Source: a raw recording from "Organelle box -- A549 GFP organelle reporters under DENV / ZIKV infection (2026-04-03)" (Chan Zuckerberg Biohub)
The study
Live A549 human lung adenocarcinoma cells, each well carrying one GFP-tagged organelle marker, were imaged in 3D every 6 h on a spinning-disk confocal, in two uninfected wells, a Dengue-virus well and a Zika-virus well. Filming began a few hours after virus was added to the infected wells; no dose is given.

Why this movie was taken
It is one of 16 uninfected control fields (wells A2 and B2) with this marker, for comparison with 9 Dengue and 9 Zika fields. This field is from well B2. Left, grey: GFP-tagged NCLN, an endoplasmic reticulum marker, as a maximum projection that may not span the whole cell depth (gamma 0.7, fixed contrast; brightest parts can saturate). Right, grey: label-free phase of the same field, one plane. 0.352 µm per pixel. Only 4 frames, at 0, 6, 12 and 18 h after the first frame, so cells can move, divide or detach unseen between frames. No channel reports infection, and bleaching, drift and focus are uncorrected. Fields of one well may overlap. The field was not chosen for what it shows and may be uneventful.

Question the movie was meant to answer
Without added virus, what do the ER-marker signal, cell shape and cell number do over 18 h, as a baseline for the infected wells?

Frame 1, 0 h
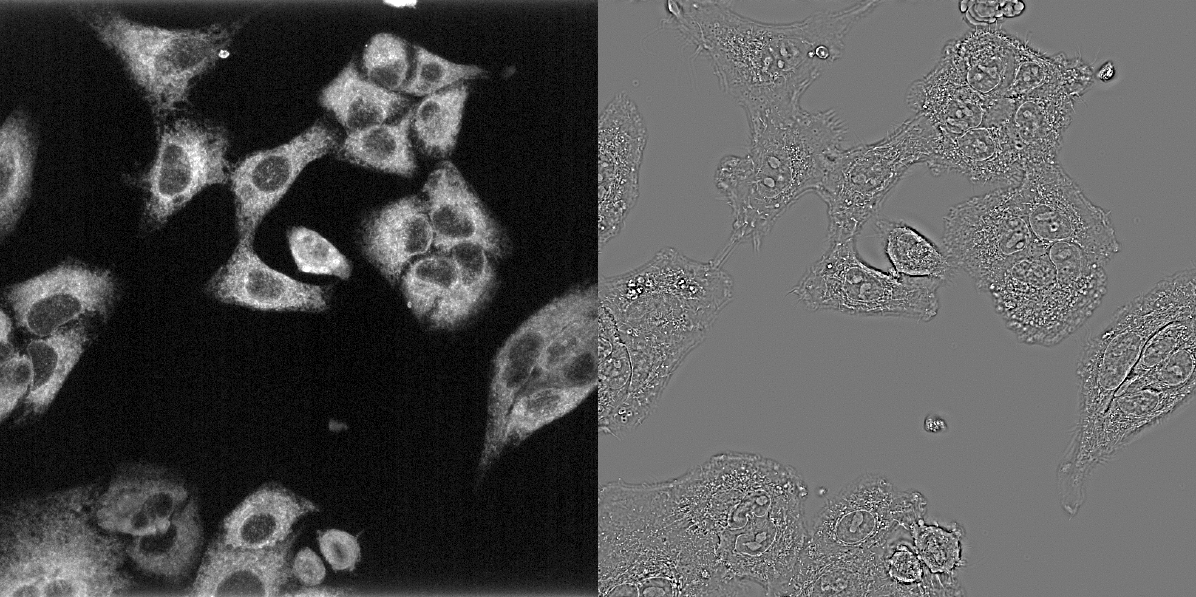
These A549 lung carcinoma cells carry GFP on NCLN (nicalin), an ER membrane protein. In other work, nicalin partners with TMEM147 and NOMO at the Sec61 translocon, where ribosomes insert multi-spanning membrane proteins [PMC7505659]. The marker therefore reports mainly ER membrane, including the outer nuclear envelope continuous with it. Dengue and Zika remodel this same membrane into replication sites, so the uninfected well asks how much ER and cell shape vary through growth, migration and crowding alone.

At the start, the cells are mostly spread and attached, living as small islands with much open substrate. NCLN fills the cytoplasm as a fine, grainy network, densest around the nucleus and thinning toward the margins, where phase shows lamellae reaching beyond the detectable ER. Nuclei are largely excluded and outlined by NCLN rims, and phase shows prominent nucleoli, so most cells look to be in interphase with an orderly ER.

Stress or loss of cells is probably part of this baseline already. A refractile, blebbed mass with saturating NCLN signal sits at the upper field edge, probably dying or detached cells, and two adjoining cells of the right-hand cluster have a beaded margin yet a normal-looking ER. A compact cell beside an elongated one is the brightest attached cell, probably because its ER is stacked into a thicker body, though higher expression is possible. Two small rounded cells at the lower island could be poorly attached, dying or near division; one frame cannot decide.

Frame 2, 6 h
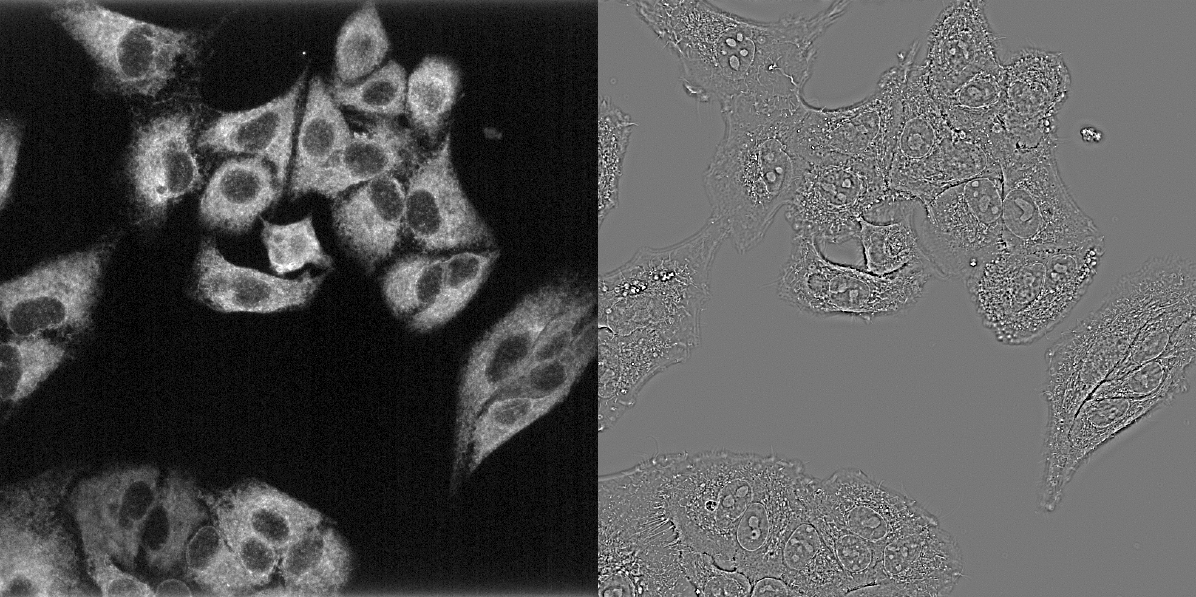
The islands are growing together, mainly through migration, while the ER keeps its ordinary interphase layout. Where one elongated cell bridged the two groups, a broad triangular cell and a rounder one now lie against the upper cluster, and this group has about one more cell than before. The bridging cell may have divided and its daughters respread, but a neighbour could equally have shifted into the space or a cell entered from above, since the neighbours moved too far to trace. Phase shows the cells' lamellae now meeting across much of the gap that separated the upper and middle clusters.

The two small rounded cells at the lower island are gone. Flattened cells with clear nuclei occupy that edge, and the local count is similar, which favours newly divided daughters respreading over dying cells, though detachment and replacement remain possible. The blebbed, saturating mass at the upper edge has also left the field; floating or dead cells may simply have washed away.

The compact bright cell is still attached, now angular with drawn-out corners, as if under tension, and still shows round NCLN-poor areas, possibly vacuoles or its nucleus. The crescent-shaped cell beneath it has begun to form a faint round NCLN-poor body beside its nucleus. Elsewhere NCLN remains a fine network around dark nuclei, so rearrangement on this scale leaves ER organisation broadly intact without added virus.

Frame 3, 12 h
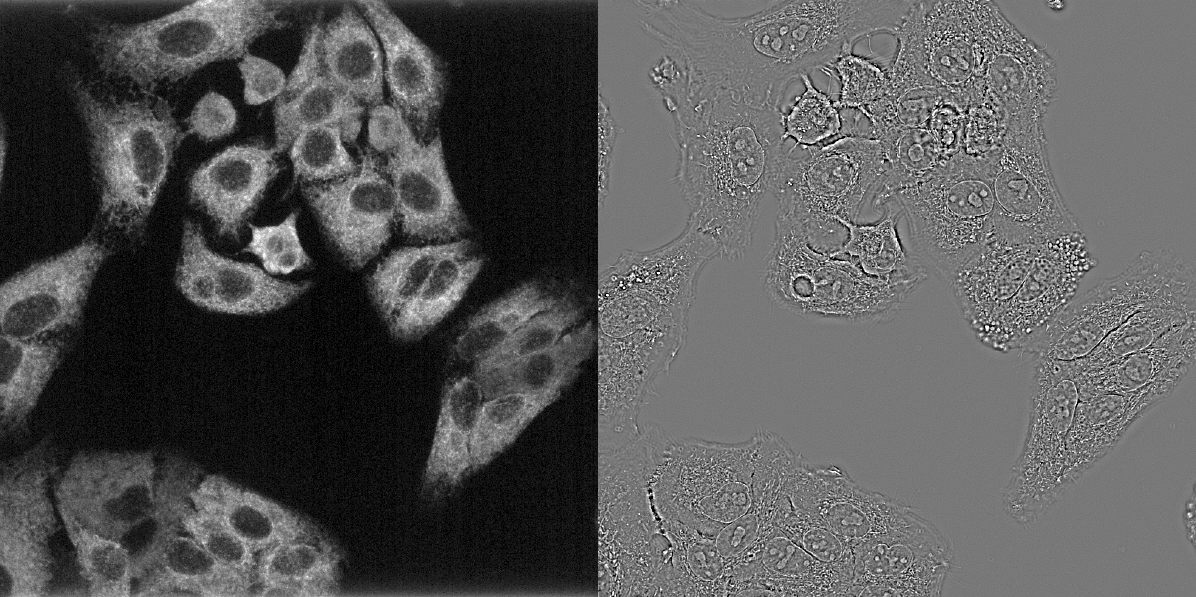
Proliferation is now probably the main change: the upper cluster contains two pairs of small, compact cells that look like recently divided daughters. One pair lies where a broad triangular cell was at 6 h, still tethered to neighbours by fine strands, probably retraction fibres; the other sits among the packed cells. NCLN fills all four almost evenly, with faint nuclei, as expected if small reforming nuclei lie within thick, ER-rich cytoplasm. Mitosis itself went unseen, so retraction under stress remains possible. The right-hand island also gains about one nucleus, again suggesting division.

The angular bright cell persists with its round NCLN-poor areas, one of which may be its nucleus. In the crescent-shaped cell beneath it, the round NCLN-poor body that was faint at 6 h is now sharply rimmed, so it has matured over at least one interval, perhaps as a vacuole or engulfed material. The two cells at the cluster's lower edge, already lightly beaded at 0 and 6 h, now carry about twice as many refractile beads along their margins, possibly blebs or vesicles, yet keep orderly ER. Rounding, inclusions and beading therefore belong to the virus-free baseline.

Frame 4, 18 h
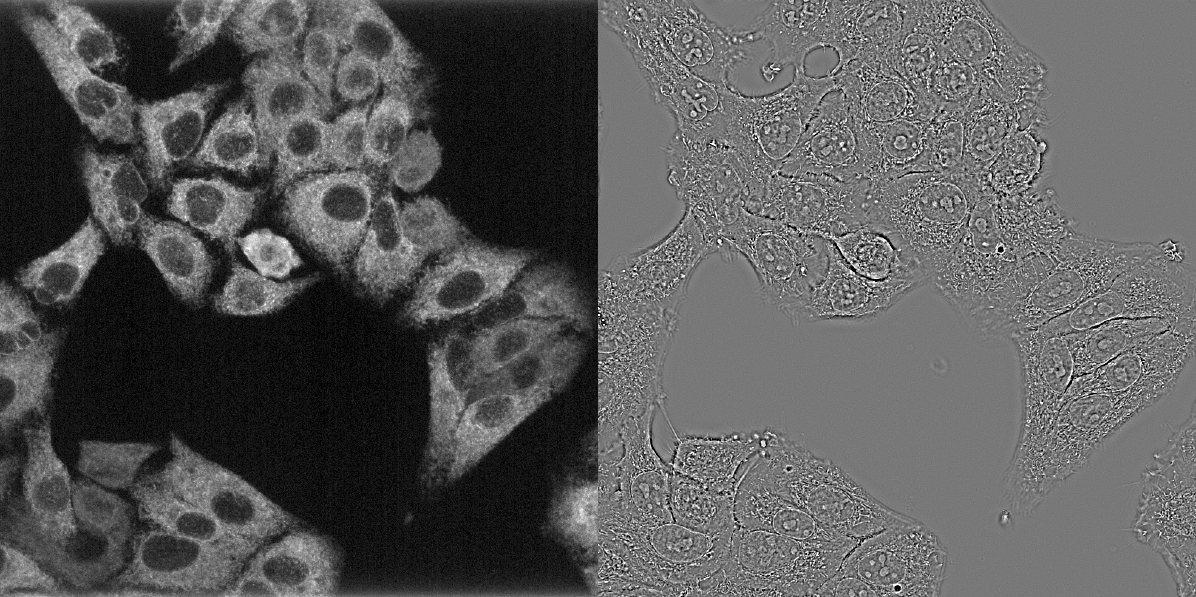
Flatter cells now occupy the places of the small paired cells from 12 h, which strengthens the reading that those were daughters of division: they have distinct nuclei inside NCLN-rich cytoplasm, so interphase ER layout probably returns within 6 h. Division probably continues. In the lower-left island, where two dim cells lay at 12 h, two small evenly filled cells with faint or hidden nuclei now lie beside a dim spread one; all three share the low NCLN level, as daughters of a dim mother would. One compact cell at the upper cluster's right edge has also rounded up, through division or retraction. Growth and migration have joined this cluster to the right-hand island, though open substrate remains.

The bright cell persists but is rounder, still compact and perhaps losing adhesion. The crescent-shaped cell has shrunk and its inclusion is no longer distinct; another cell lies beside it, either a sister or an arrival. The beaded margins are gone where the cluster meets the right-hand island, so that change was probably reversible if the same cells remain there.

Several left-side nuclei are folded, lobed or budded, with NCLN lining the clefts; one adjoins a small rimmed body, possibly a lobe or micronucleus. Other virus-free fields also contain lobed nuclei, so infected wells need this comparison. NCLN shows no widespread reorganisation.

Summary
NCLN sits in ER membrane, where it helps ribosomes insert membrane proteins, so its GFP maps the ER and the outer nuclear envelope. In these virus-free A549 cells, the ER kept its interphase layout through 18 h of growth and migration: a fine network, densest around a mostly NCLN-poor nucleus and thinning into the lamellae. At 0 h the cells formed separate small islands, with a blebbed, saturating mass at the field edge that was probably dying cells and was gone by 6 h. By 6 h the upper islands were merging, and flattened cells occupied the place of two small rounded ones. At 12 h small paired cells, evenly filled with NCLN, appeared in the upper cluster, probably daughters of unseen divisions. By 18 h flat cells with clear nuclei lay in their places, so ER order probably returns within one interval as daughters respread; a new compact pair had appeared in the lower-left island, and the upper cluster had joined the right-hand island. Beaded margins were present from 0 h, peaked at 12 h and were gone at 18 h; one cell formed an inclusion by 6 h and no longer showed it clearly at 18 h. None of this came with a wider ER change.

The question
The movie answers this partly. Cell number rose, by eye from roughly 30 to 40 nuclei (0 versus 18 h), and the cells' cover in phase rose from about 54% to 66% of the field, although migration across the field edges contributes; a cell entering at the lower right at 18 h shows this. Cell shape fluctuated: compact cells at 12 h gave way to spread ones at 18 h, and crowding packed the upper cluster. NCLN distribution stayed reticular and perinuclear in all four frames, with no widespread clumping, vacuolation or loss. The brightest cytoplasm dimmed by about a fifth over 18 h (95th percentile within the cells, gamma undone), while the mean over cell-covered area stayed flat. A similar dimming of the brightest regions occurred in one other field of this well, one of the other uninfected well and one Zika field, so it cannot be read as infection or ER loss; bleaching, spreading, focus and the unknown projection depth could each contribute. One field cannot define the well's variability, and division and death between frames remain inferred.

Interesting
1. Several left-side nuclei are lobed, clefted or budded at 18 h, with NCLN lining the clefts, whereas nuclei there looked mostly smoother at 12 h. Mitotic errors or mechanical strain could cause this. The shapes are clear, and lobed nuclei occur in other virus-free fields; the cause and cell identities are uncertain. A histone reporter with lamin staining and 10-min imaging would separate the two causes.

2. One compact, bright cell apparently persists through all frames, contracting, becoming angular, then rounding, without visibly dividing or spreading. It may be stressed, dying slowly or arrested, its brightness reflecting thickness or more NCLN. I am fairly sure it persists and unsure why. Caspase and viability dyes, with signal normalised to cell volume, would test this.

3. Some cells in the lower-left island carry roughly half the NCLN signal of brighter neighbours in every frame, and at 18 h a compact, daughter-like pair there is equally dim. Dim cells also occur in other virus-free fields. Lower expression passed to daughters fits, since these cells stay dim even when compact, but unequal sampling of depth could contribute. Confidence is high for the difference and low to moderate for inheritance. Lineage tracking, full-depth stacks and a second ER marker would test it.

